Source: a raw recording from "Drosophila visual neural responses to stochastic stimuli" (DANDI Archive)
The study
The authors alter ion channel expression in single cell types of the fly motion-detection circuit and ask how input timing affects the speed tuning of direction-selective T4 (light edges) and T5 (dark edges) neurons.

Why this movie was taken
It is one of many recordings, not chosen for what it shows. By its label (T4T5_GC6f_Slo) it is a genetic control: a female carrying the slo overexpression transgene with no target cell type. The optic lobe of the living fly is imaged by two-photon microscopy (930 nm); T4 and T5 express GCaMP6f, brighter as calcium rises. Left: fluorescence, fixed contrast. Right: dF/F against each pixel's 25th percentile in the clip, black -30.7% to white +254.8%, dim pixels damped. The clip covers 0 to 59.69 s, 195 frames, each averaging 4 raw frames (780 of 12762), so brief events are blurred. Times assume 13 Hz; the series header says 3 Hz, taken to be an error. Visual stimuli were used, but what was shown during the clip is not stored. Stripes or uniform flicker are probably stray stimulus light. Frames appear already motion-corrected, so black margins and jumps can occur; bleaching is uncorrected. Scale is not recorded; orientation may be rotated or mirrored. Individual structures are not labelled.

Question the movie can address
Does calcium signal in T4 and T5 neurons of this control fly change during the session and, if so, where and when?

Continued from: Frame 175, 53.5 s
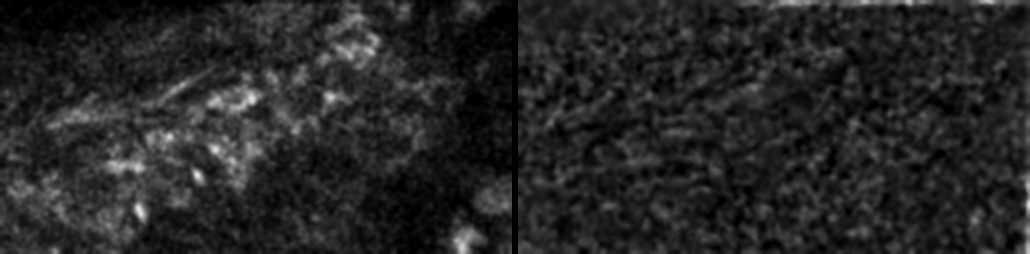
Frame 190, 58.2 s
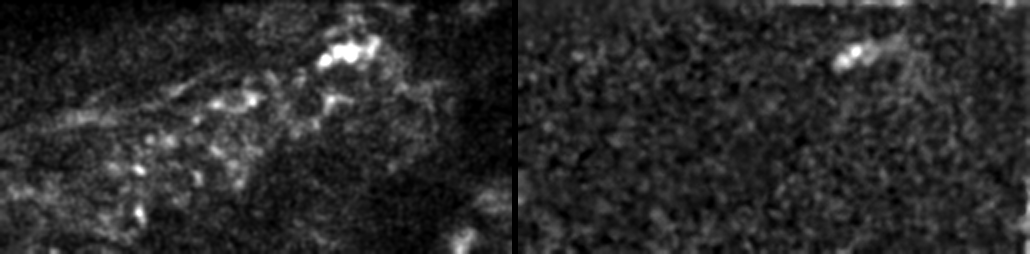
T4/T5 neurites at the end of the band with the lobed cluster take up calcium again, after more than 20 s without a large response there. The cluster is at rest at 57.5 s; at 57.8 s the calcium rise begins at its tip nearest the middle, and by 58.2 s it has spread outward to a second, brighter adjoining site, with a weaker tail along the cluster and a faint rise in the fine neurites beyond it. The whole onset therefore took about half a second. The cluster brightens strongly while the rest of the band stays near baseline, so calcium entry explains this far better than the slight change in the thin process.

The two sites are probably boutons of strongly depolarized neighbouring cells; the weak surround could be less driven columns or out-of-focus neurites. The same cluster led the bouts at 8.9 and 34.5 s, so onsets at this end are about 26 and 23 s apart. Other flies in this dataset, recorded from the same point of their sessions, also become active near 9 to 14, 32 to 38 and 57 to 60 s, and such shared timing would be unlikely for spontaneous activity. A repeated visual stimulus is therefore the likelier cause, though what was shown remains unknown. No advance toward the middle is visible yet.

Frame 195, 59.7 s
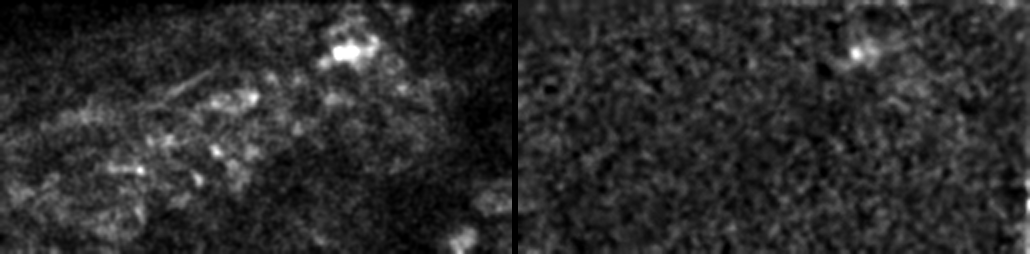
The T4/T5 response at the band's end peaks, holds for about a second and is fading as the clip closes. By 58.5 s calcium has risen further in the lobed cluster, and a second compact site farther from the middle has joined, linked to it by a faint arc of neurites. That site weakens from 58.8 s, while the cluster stays strongly loaded to 59.4 s, longer than a single brief input would suggest, so its drive probably continued.

By 59.7 s the cluster and the outer site have both fallen by a little under half within one frame, leaving one bright punctum and a weak neighbour as the clearest signals. Their equal fractional decline fits drive stopping at both sites together, followed by clearance; a dark patch beside the cluster suggests slight movement may add to it.

Recruitment first ran outward, away from the middle. The bouts near 9 and 35 s also began in the cluster and reached the outer site within about 0.6 s, so all three share this opening sequence. In those bouts the middle followed; here it has not clearly done so about 1.9 s after onset. Repeated drive entering through the same columns is well supported, but a single recurring path along the band is not. The process-flanked half stays quiet, and the clip ends before recovery is complete.

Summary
T4 and T5 neurons compute the direction of moving light and dark edges, and depolarization admits calcium that GCaMP6f reports. Their neurites, probably in lobula plate neuropil, spent most of the clip near resting calcium, interrupted by local bouts at both ends of the band. At 8.0 s puncta and neurites at the end flanked by the thin process fired briefly and cleared within 0.6 s. From 8.9 s the opposite end, with the lobed cluster, took up calcium, and mid-band neurites followed by 9.5 s. Most signal was gone by 11.1 s, but the cluster stayed slightly elevated; a mid-band run fired at 12.3 s and the cluster rose again weakly at 12.9 to 14.2 s. After about 20 s of near quiet, the cluster led a second bout at 34.5 s. Mid-band sites joined from 35.7 s, both edges peaked by 36.6 s, and the signal cleared by 37.8 s. At 39.7 s two sites at the process-flanked end fired strongly and recovered by about 41.2 s. The cluster became active again at 57.8 s and was fading at 59.7 s. Baseline returned after each completed episode, as expected when drive stops and calcium is extruded.

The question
The movie answers this largely for the clip. Calcium clearly changes: the arbor is quiet at 25.2 s, strongly elevated at the lobed end and middle at 9.5 s, and at the process-flanked end at 8.0 and 39.7 s, so no large part of the band is permanently silent. These rises stay local while tissue displacement is small, and mean brightness falls by only about 2% from the earlier to the later part, so bleaching is not a major cause. The movie cannot show what drove the bouts, separate T4 from T5, assign layers or test speed tuning. Absolute times depend on the assumed 13 Hz, and the clip covers only about 6% of the recording, so session-long change remains untested.

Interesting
1. The lobed cluster led all three main bouts, with onsets about 26 and 23 s apart, and the site beyond it joined within about 0.6 s each time. The middle followed within 0.6 s of onset near 9 s and after about 1.2 s near 35 s, but had not clearly responded before the clip ended. Five other flies of the dataset, two of this genotype, were also active near 9 to 14, 32 to 38 and 57 to 60 s, more in step than chance predicts. A shared stimulus schedule is therefore likelier than spontaneous activity; what was shown is unknown. Aligning the full recordings with stimulus logs would test it.

2. The two ends of the band fired at different times: the process-flanked end about 1 s before the first lobed-end bout and about 3 s after the second bout ended. Given retinotopy they may serve different parts of the visual field or receive separate stimuli. The separation is certain; its cause is not. Mapping receptive fields along the band would test it.

3. One mid-band punctum took over a second to clear after 9.5 s, with a time constant near 0.8 s, but lost most of a higher peak within 0.6 s after 36.3 s. Heavier loading cannot explain the slower recovery, and the indicator is the same, so continuing weak drive is likely, though focus changes make this tentative. Simultaneous voltage and calcium imaging, with a calcium-insensitive reference, would test it.

